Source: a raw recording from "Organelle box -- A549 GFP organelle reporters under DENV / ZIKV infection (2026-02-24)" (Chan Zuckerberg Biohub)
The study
Live human lung adenocarcinoma A549 cells, each well carrying one GFP-tagged organelle marker, are imaged in 3D every 6 h on a spinning-disk confocal: two uninfected wells, one with dengue virus and one with Zika virus.

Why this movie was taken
It is one of 9 fields of dengue well C6 filmed with this marker, part of a systematic collection comparing organelles across conditions; it was not chosen for what it shows. Left: GFP-tagged PEX3, a peroxisome marker (grey, maximum projection, which may miss part of the cells' depth; gamma 0.7, brightest parts can saturate). Right: label-free phase of the same field, one plane. There are only 4 frames, at 0, 6, 12 and 18 h after the first; filming began a few hours after virus was added, dose not given. Scale 0.352 µm per pixel. No channel reports which cells are infected. Cells can move, divide or detach unseen between frames. Contrast is fixed across movies; bleaching, drift and focus are not corrected. Fields of one well may overlap and are not independent replicates.

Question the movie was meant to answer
Do the amount, brightness or distribution of the PEX3 signal, or the cells' number and appearance in phase, change over 18 h in the dengue well, and does any change differ from that in uninfected or Zika wells?

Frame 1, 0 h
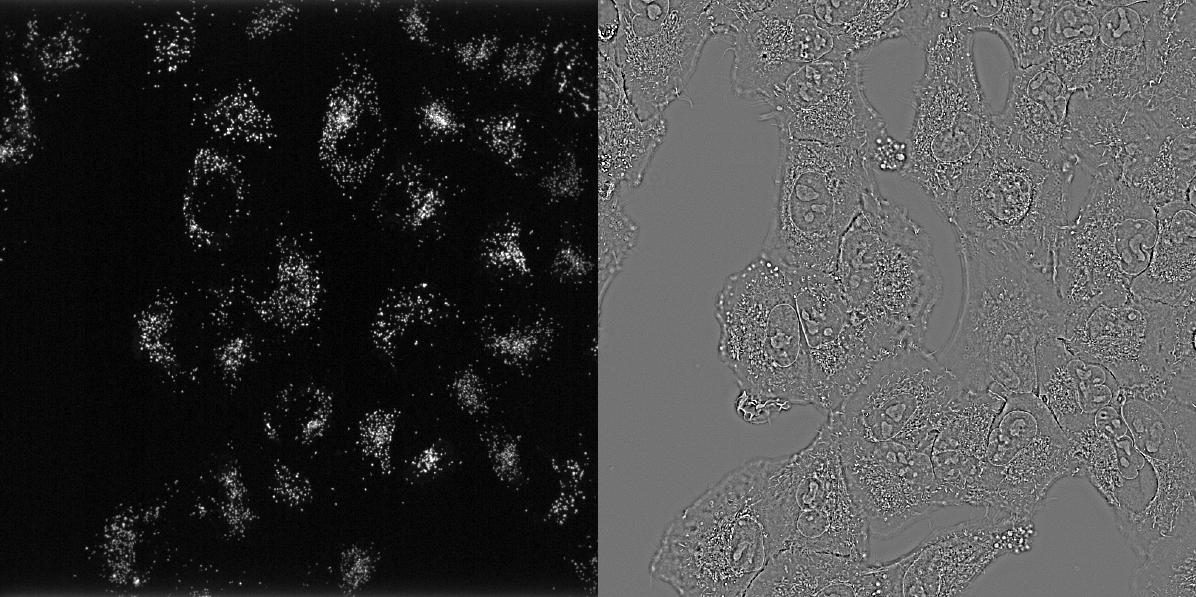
These A549 cells are maintaining separate populations of peroxisomes, small single-membrane organelles that oxidise very-long-chain fatty acids, make ether-lipid precursors and handle hydrogen peroxide. PEX3 sits in their membrane, where it docks PEX19 as it delivers newly made membrane proteins, so the GFP tag reports peroxisomes rather than virus. Here PEX3 marks discrete puncta with little diffuse signal, as expected if the tagged protein is properly inserted in peroxisomal membranes.

The peroxisomes surround the nucleus or crowd to one side of it, thinning toward the cell edge; in one cell the puncta ring a nearly empty nuclear region. Microtubule transport probably sets this arrangement. Puncta number and brightness differ between cells, so variation precedes any change we will see.

In phase, most cells are flat, spread and joined in sheets with open gaps, covering about four fifths of the field, with intact nuclei and clear nucleoli. One cell at the open margin already has a beaded edge, and small vesicle clusters sit on other edges; they may be retracting cell tips or remnants. Similar edges and clusters occur in uninfected wells, so they need not reflect infection.

In other work, dengue, West Nile and Zika infection reduced peroxisomes and their capsid proteins bound PEX19, weakening interferon signalling (PMC6678468), though a later study found that Zika capsid blocks peroxisome formation largely without needing PEX19 (PMC8874546). The experiment can ask whether PEX3 puncta decline or redistribute. Nothing here identifies infected cells, and filming began after virus addition, so this is not an uninfected baseline.

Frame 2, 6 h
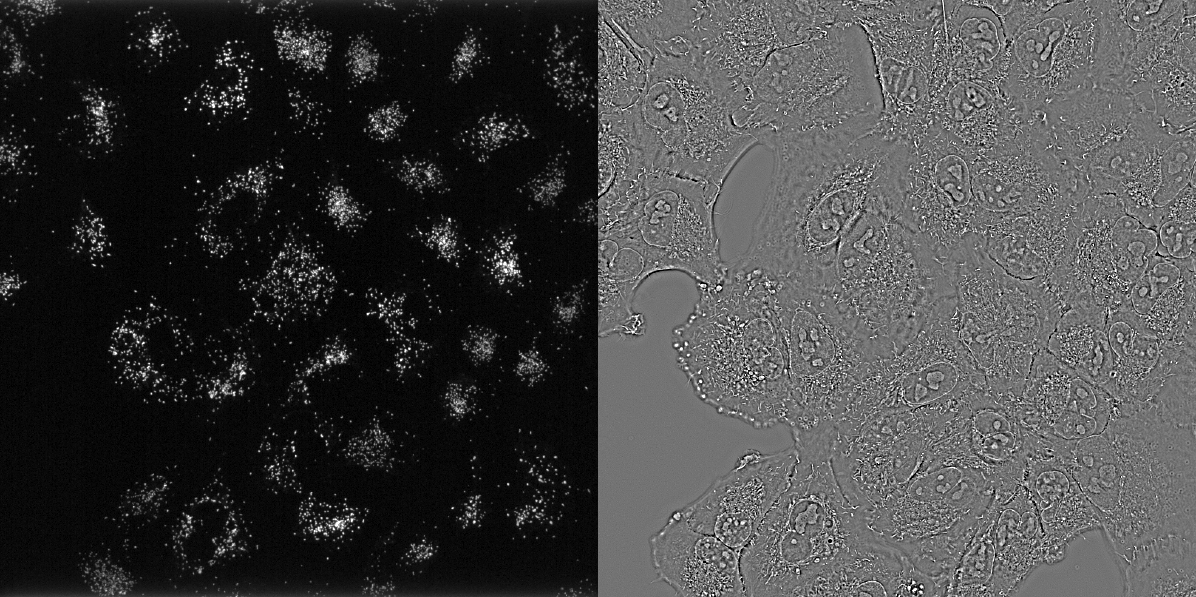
The A549 sheet is still spreading and filling: cells have closed several gaps between neighbours and extended into open space, raising coverage from about 79% to 91% of the field. Migration explains much of this, but division probably contributes. Where one broad cell lay at the lower margin, two small cells now abut, each with a small nucleus holding several nucleoli and its own peroxisome cluster, as expected of recent daughters. The 6 h interval hides mitosis itself, and shuffling makes most cells hard to match.

The peroxisome population persists through this movement. PEX3 remains in discrete puncta, without obvious diffuse signal, and the number of puncta per covered area is unchanged. Some cells gather puncta beside the nucleus, while others disperse them; a broad cell near the centre, probably the one seen there before, now holds its puncta typically about 13 µm from their densest point, against 10 µm earlier. Cell flattening and microtubule transport could do this without new peroxisomes forming.

The cell with the beaded edge keeps that edge, its granular cytoplasm and many puncta, so it has lived with this surface for at least 6 h; beading here is not a quick step to death, nor evidence of infection. A capsid-driven loss of peroxisomes is not evident, though early infection or few infected cells could hide it.

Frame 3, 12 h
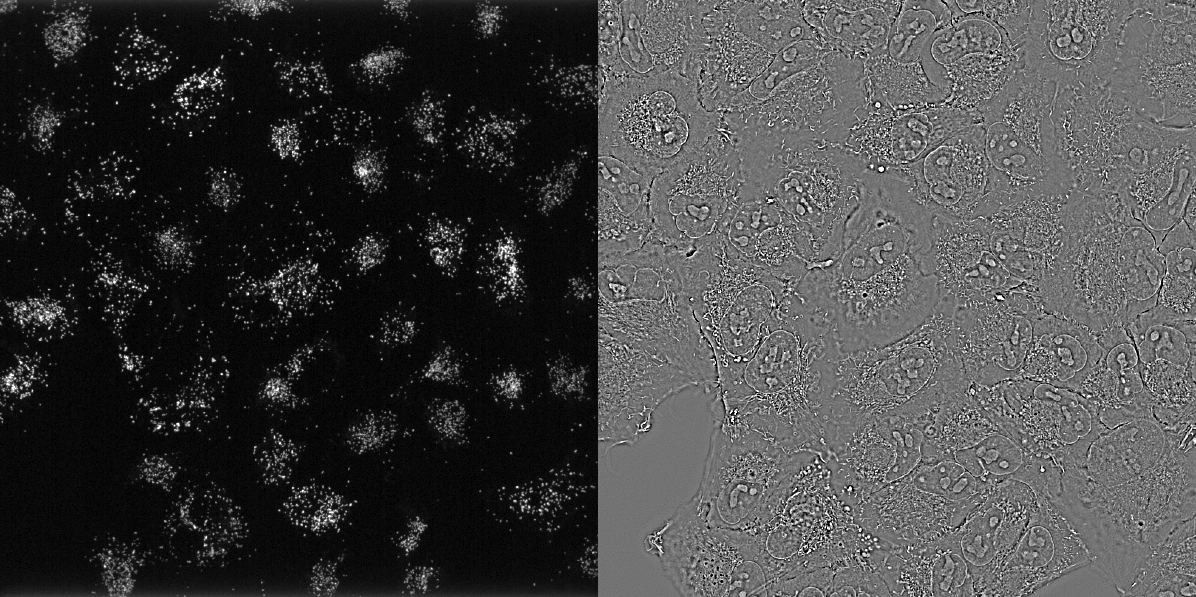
The A549 cells keep closing the sheet: neighbours have joined across the openings that separated two parts of it, and cells now occupy much of the open space along one margin, bringing dense peroxisome populations with them. About 96% of the field is covered, and nuclei number in the mid-forties against nearly forty before. Migration, spreading and probably unseen divisions explain this, so more puncta in that area need not mean peroxisome proliferation; puncta per covered area rise only slightly. The beaded cell can no longer be identified confidently. Cells with large intact nuclei, smooth edges and scattered, partly coarse puncta occupy its area, so it may have spread and lost its beads rather than died.

PEX3 remains punctate, without obvious diffuse signal or field-wide loss. The broad central cell, recognisable by its hooked nucleolus, now packs its granular organelles tightly against one side of the nucleus, leaving a wide, smooth margin. Its peroxisomes do not follow completely: some are dense in that zone, but many stay scattered beyond it, and their overall spread is about as wide as 6 h earlier. Peroxisomes are therefore probably positioned partly independently of the other granules, which fits shifting transport or cell shape better than progressive viral damage.

A capsid-driven loss of peroxisomes is still not evident, but a few affected cells could be hidden within this cell-to-cell variation.

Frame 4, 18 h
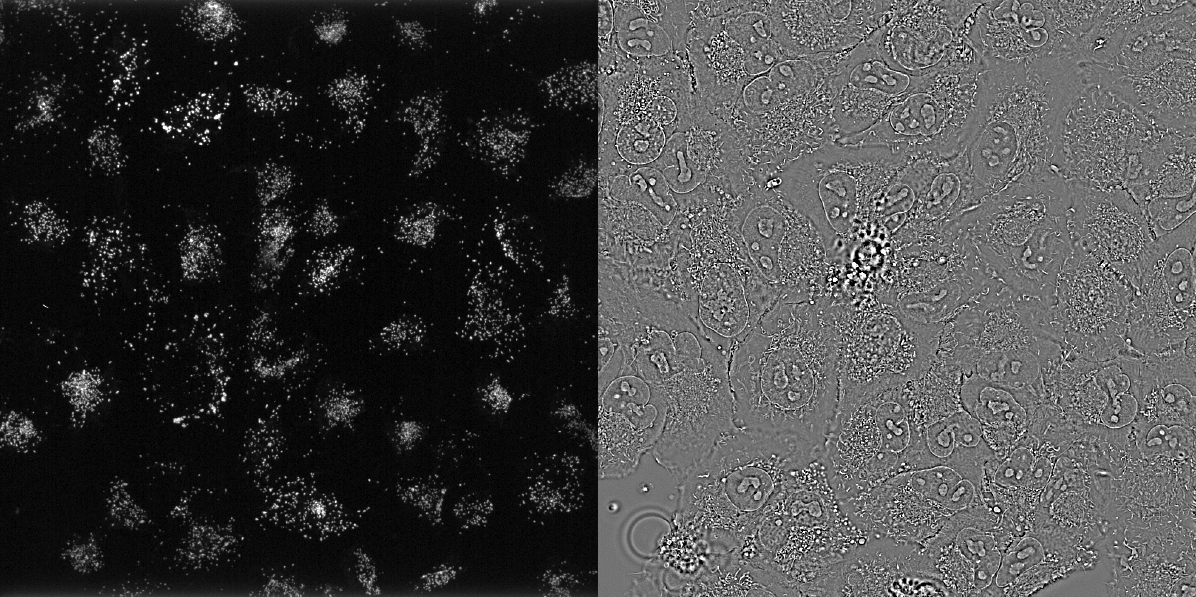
The A549 cells have nearly closed the sheet, covering about 99% of the field, and the remaining marginal gap has shrunk. On top of this closed sheet, a refractile, blebbed body now sits near the former position of the broad central cell, with similar bodies at the gap margin and lower edge. The central one is probably a dying cell, although rounding or debris from another cell is possible. PEX3 there is hazier than in neighbours, around puncta that persist: defocus from a raised cell could do this, as could membrane breakdown releasing the protein. Its origin is hidden by the 6 h gap, and intact nuclei close by mean the central cell may simply have moved.

Most neighbours keep normal nuclei and punctate PEX3, and puncta per covered area hold steady, so field-wide peroxisome loss is still not evident. A few cells carry fewer, coarser puncta. In one upper cell, probably the one there at 12 h, detected puncta fall from about 70 to 60 while the brightest gain roughly a quarter in peak signal, and total PEX3 signal barely changes. The same material in fewer, brighter spots suggests peroxisomes clustering, or enlarging because fission has slowed, more than a rise in tag expression, although saturation may hide some increase. Coarse puncta existed earlier in some cells, and other dengue fields do not gain them, so dengue cannot be assigned as the cause.

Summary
These A549 cells keep peroxisomes as many separate organelles, and PEX3 in the peroxisomal membrane helps import other membrane proteins through PEX19. Microtubule transport and cell shape probably decide whether peroxisomes gather beside the nucleus or spread outward.

At 0 h the cells form a loose sheet with open gaps, one margin cell has a beaded edge, and PEX3 marks puncta whose number, brightness and arrangement differ between cells. By 6 h cells have spread into several gaps, one margin cell has probably divided, and the beaded cell still holds many puncta. By 12 h neighbours have joined across most of the open area; the broad central cell has packed its granular organelles beside the nucleus, yet its peroxisomes stay about as dispersed as at 6 h. By 18 h the sheet is nearly closed. A refractile, blebbed body, probably a dying cell, lies near where that central cell had been, with hazy PEX3 signal, and similar bodies sit at the gap margin and lower edge. Most other cells keep intact nuclei and punctate PEX3, but a few carry sparse, coarse puncta.

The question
Partly. PEX3 stays punctate, with no field-wide loss or diffuse release. Coverage rises from about 79% to 99% and nuclei from roughly 30 to the high forties, by migration and probably division. Detected puncta rise by about 29% in step with coverage, so puncta per covered area barely change (5.9 to 6.1 per 100 µm²); puncta per nucleus may fall slightly as cells crowd and overlap. The brightest puncta dim by about 10%.

In single comparison fields the picture is similar: density goes from 5.7 to 6.1 and 5.4 to 6.8 in the two uninfected wells, 6.1 to 6.4 with Zika, and 5.5 to 5.7 and 6.3 to 7.2 in two more dengue fields. Bright puncta dim by 9 to 20% in the uninfected fields, 13 to 21% in the other dengue fields and hardly at all in the Zika field. The sheet fills in every field. Blebbed or refractile bodies also appear in the Zika field and another dengue field but not in a third; uninfected fields show rounded or raised cells, one probably mitotic. So no dengue-specific change is evident, but one to three fields per well cannot exclude a small one. Infected cells are not identified, and peroxisome loss in published Zika work was measured at 48 h (PMC6678468), so a late or minority effect could be missed.

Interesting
1. One upper cell's puncta become fewer and brighter by 18 h (about 70 to 60 since 12 h, brightest up by roughly a quarter) while its total PEX3 signal barely changes. Clustering or slower fission fits this better than rising expression; PEX3 overexpression itself clusters peroxisomes and marks them for autophagy in other cells (PMC8147788). Confidence is moderate for the change, low for the cause. Image every few minutes at higher resolution, with catalase, DRP1, ubiquitin and dengue NS3 stained afterwards.

2. At 18 h several nuclei lie close around the central refractile body. Neighbours may be closing beneath a dying cell and extruding it, as other epithelia do with lamellipodia and actomyosin cables (PMC7810754); crowding alone could look similar. Confidence is low. Image actin and a caspase reporter in 3D, with uninfected controls.

3. At 12 h the central cell's granular organelles pack tightly beside the nucleus while many peroxisomes stay scattered beyond them. Peroxisomes may be placed by different motors or adaptors; spreading or cell-cycle stage could also matter. Confidence is moderate for the mismatch, low for the cause. Track single cells with microtubule, mitochondrial and cell-cycle reporters, and test nocodazole.

